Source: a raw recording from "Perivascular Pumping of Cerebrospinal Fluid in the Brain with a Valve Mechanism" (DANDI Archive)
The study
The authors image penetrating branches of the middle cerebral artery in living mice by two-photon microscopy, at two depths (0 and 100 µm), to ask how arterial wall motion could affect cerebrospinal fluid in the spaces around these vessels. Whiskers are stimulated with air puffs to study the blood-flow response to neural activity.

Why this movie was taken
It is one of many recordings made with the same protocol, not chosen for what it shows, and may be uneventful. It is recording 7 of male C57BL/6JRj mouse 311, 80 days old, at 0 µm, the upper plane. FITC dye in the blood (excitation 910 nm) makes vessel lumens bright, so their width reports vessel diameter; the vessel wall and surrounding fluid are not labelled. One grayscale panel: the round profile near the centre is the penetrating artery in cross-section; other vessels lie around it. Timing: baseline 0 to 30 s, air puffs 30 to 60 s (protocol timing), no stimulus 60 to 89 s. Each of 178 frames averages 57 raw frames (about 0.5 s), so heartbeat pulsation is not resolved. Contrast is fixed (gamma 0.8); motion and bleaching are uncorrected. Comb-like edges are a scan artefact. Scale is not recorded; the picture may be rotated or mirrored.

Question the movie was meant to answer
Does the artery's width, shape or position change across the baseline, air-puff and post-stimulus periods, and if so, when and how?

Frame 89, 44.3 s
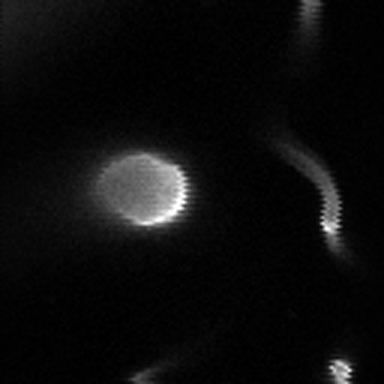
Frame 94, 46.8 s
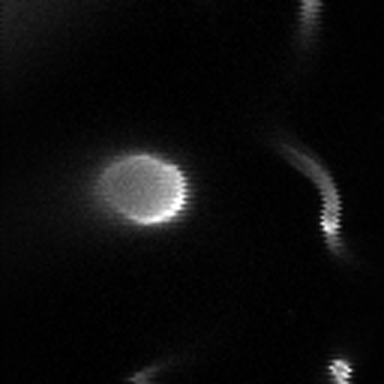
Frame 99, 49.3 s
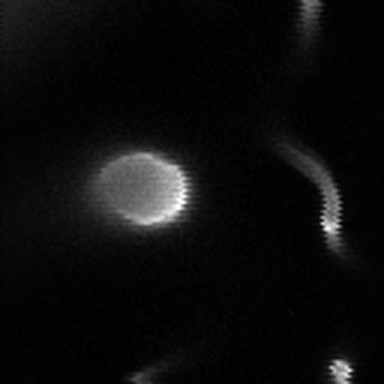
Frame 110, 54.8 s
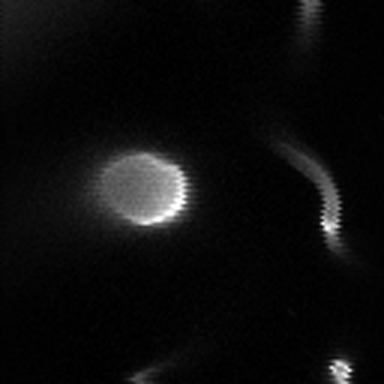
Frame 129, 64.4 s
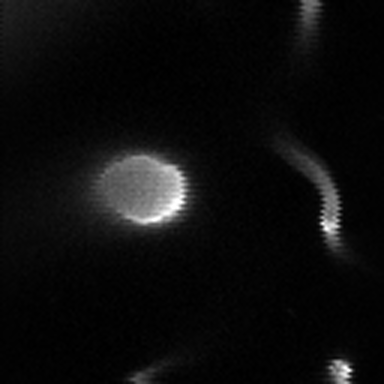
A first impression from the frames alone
A second abrupt dilation during the same puff train, not locked to any scheduled event. Frames: the lumen recoils to about 5% above baseline width near 47.3 s, widens to 11% by 50.3 s with both axes growing together, then narrows slowly. Its rise is about as fast as the first dilation. By my notes, this mouse's other recordings re-dilate at different times. Inference: smooth muscle receives a fresh relaxing signal, perhaps from a bout of running, whisking or arousal, renewed neuronal firing, or vasomotion made larger by the stimulus. Perivascular fluid near this artery may then be driven by internally timed events rather than by the puffs. The cause is unknown.

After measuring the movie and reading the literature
Brain artery re-dilates unpredictably while whiskers are puffed
While a mouse's whiskers are puffed, its brain artery widens and later widens again: in six recordings from three mice the first widening came at almost the same moment, but the clear later ones, seen in five of the six, came at different moments of the puff period, for reasons not recorded.

The penetrating artery of mouse 311 does dilate a second time during the puffs. Its area-equivalent diameter falls from about +11% at 39 s to +4.3% at 47 s, rises to +9.3% by 50 s, and declines slowly. Both axes grow together. The rise, 4.5% in 2 s, is three times the largest in this recording's baseline and three quarters as fast as the first dilation. Averaging over 0.5 s cannot create it, and no frame is repeated or spliced. The tissue shifts with the diameter at zero lag, as expected if the swelling artery pushes it, but timing does not settle which moves which. A small focus contribution is possible, since capillary brightness and width weakly follow the diameter.

Six recordings from three mice show how general this is. The first dilation reaches half-rise at 33.2-33.6 s in 6 of 6 movies, and traces from 30 to 38 s correlate at 0.94. Clear later dilations occur in 5 of 6 movies, from 2 of 3 mice: seven events with half-rises spread from 41.8 to 58.9 s. Equal windows after 38 s show no positive correlation between recordings. A fixed second train or pause does not fit. Irregular puffs remain possible, because no stimulus log exists.

The first reader inferred that internal events, rather than the puffs, drive these dilations. The data support half of that. The largest late-puff rise exceeds anything in baseline or after the puffs in 6 of 6 movies (circular-shift p = 0.0006), and rises of at least 2.5% number 0, 8 and 0 in baseline, late puffing and afterwards, one of the eight being a recovery. Yet at a 2% threshold the counts are 2, 8 and 2, so the concentration is strong but not absolute, and the 2.5% cut was chosen after seeing the data.

What is seen is timing; the cause is untested. I favour an irregularly renewed, puff-dependent drive, either cortical or through provoked whisking, startle or movement (about 50%). Image jitter was raised at some re-dilations and not others, so movement is neither shown nor excluded. Vessel ringing and a delayed astrocyte-dependent phase also remain open. Perivascular fluid is unlabelled, so its motion is not measured.

The source paper could not be opened. The nearest paper opened, PMC9780254, reports a bimodal response of penetrating arterioles to 30-s puffs in awake mice, so a second component is known. What is left, within the passages read, is its appearance as abrupt single-trial events at unaligned times.

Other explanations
(a) Spontaneous run, whisk or arousal unrelated to puffs, about 12%. For: movement dilates arterioles in awake mice (PMC8802326); image jitter at 47.3 s is above the baseline 95th percentile (0.217 against 0.116 px) and at 43.3 s in 314 r2 (0.326 against 0.097). Against: 0 rises of 2.5% in 354 s outside puffing; jitter at other re-dilations is ordinary (22nd-76th percentile), and dilation itself moves tissue.
(b) Ringing or vasomotion amplified by the stimulus, about 17%. For: a myogenic model gives ~0.1 Hz oscillation (PMC13138759), and some gaps are 8-16 s. Against: irregular gaps, no comparable baseline oscillation, and that model says activity disrupts it. No test here separates it from gating.
(c) Delayed second phase of sustained hyperaemia, astrocyte-dependent, about 12%. For: PMC9780254. Against: abrupt, sometimes two per train, unaligned.
(d) Irregular or missed puffs, about 7%. A fixed programmed pause is contradicted by the timings of 5 of 6 movies; irregular delivery is untested.
(e) Axial or lateral motion as the main cause, about 2% for the main movie. Less secure in 314 r2, where side-vessel brightness and shift follow diameter (r 0.77 to 0.80 at zero lag), and in 311 r9, where image decorrelation is high at 56.8 s (0.055 against a baseline 95th percentile of 0.019).

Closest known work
Nearest opened: PMC9780254 (passages only). Same: penetrating arterioles, 30-s whisker air puffs, fast first dilation within 5 s, a second component, and two drops in smooth-muscle calcium (about 2.5 s and 20-30 s). Differs: awake mice, averaged progressive late phase. Left as new, in the passages read: abrupt single-trial re-dilations at unaligned times within the train.
PMC8802326 (opened): body and facial movement drives arterial dilation; explains rival (a).
PMC13138759 (opened): model of ~0.1 Hz myogenic oscillation; cites biphasic pre-capillary dilation in sustained hyperaemia.
PMC9010417 (opened): locomotion and whisker responses add roughly linearly; blood volume, not vessel width.
PMC7441569 (opened): dilation-driven perivascular exchange and tissue deformation; no re-dilation timing.
PMC12567072 (opened): valve modelling, cites the source.
PMC11023696 (not opened, abstract): vasomotion locked to a visual stimulus, unlike this.

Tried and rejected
Splice, saturation or display artefact: rejected. Motion or focus as main cause in the main movie: unlikely, though tissue shift and some side-vessel signals do follow diameter. Programmed second train or pause: contradicted by the spread of times; irregular delivery untestable. Image jitter as a movement marker: inconclusive and partly against me. My first comparison of early and late correlations used unequal windows and detrended only the late one; repeated with equal 8-s windows and both treatments, the contrast holds. Strict confinement to puffs: weakened by the 2% threshold (2/8/2, p = 0.007). Post-stimulus traces also correlate between movies (62-88 s, r 0.60 raw, 0.33 detrended), probably the shared slow return.

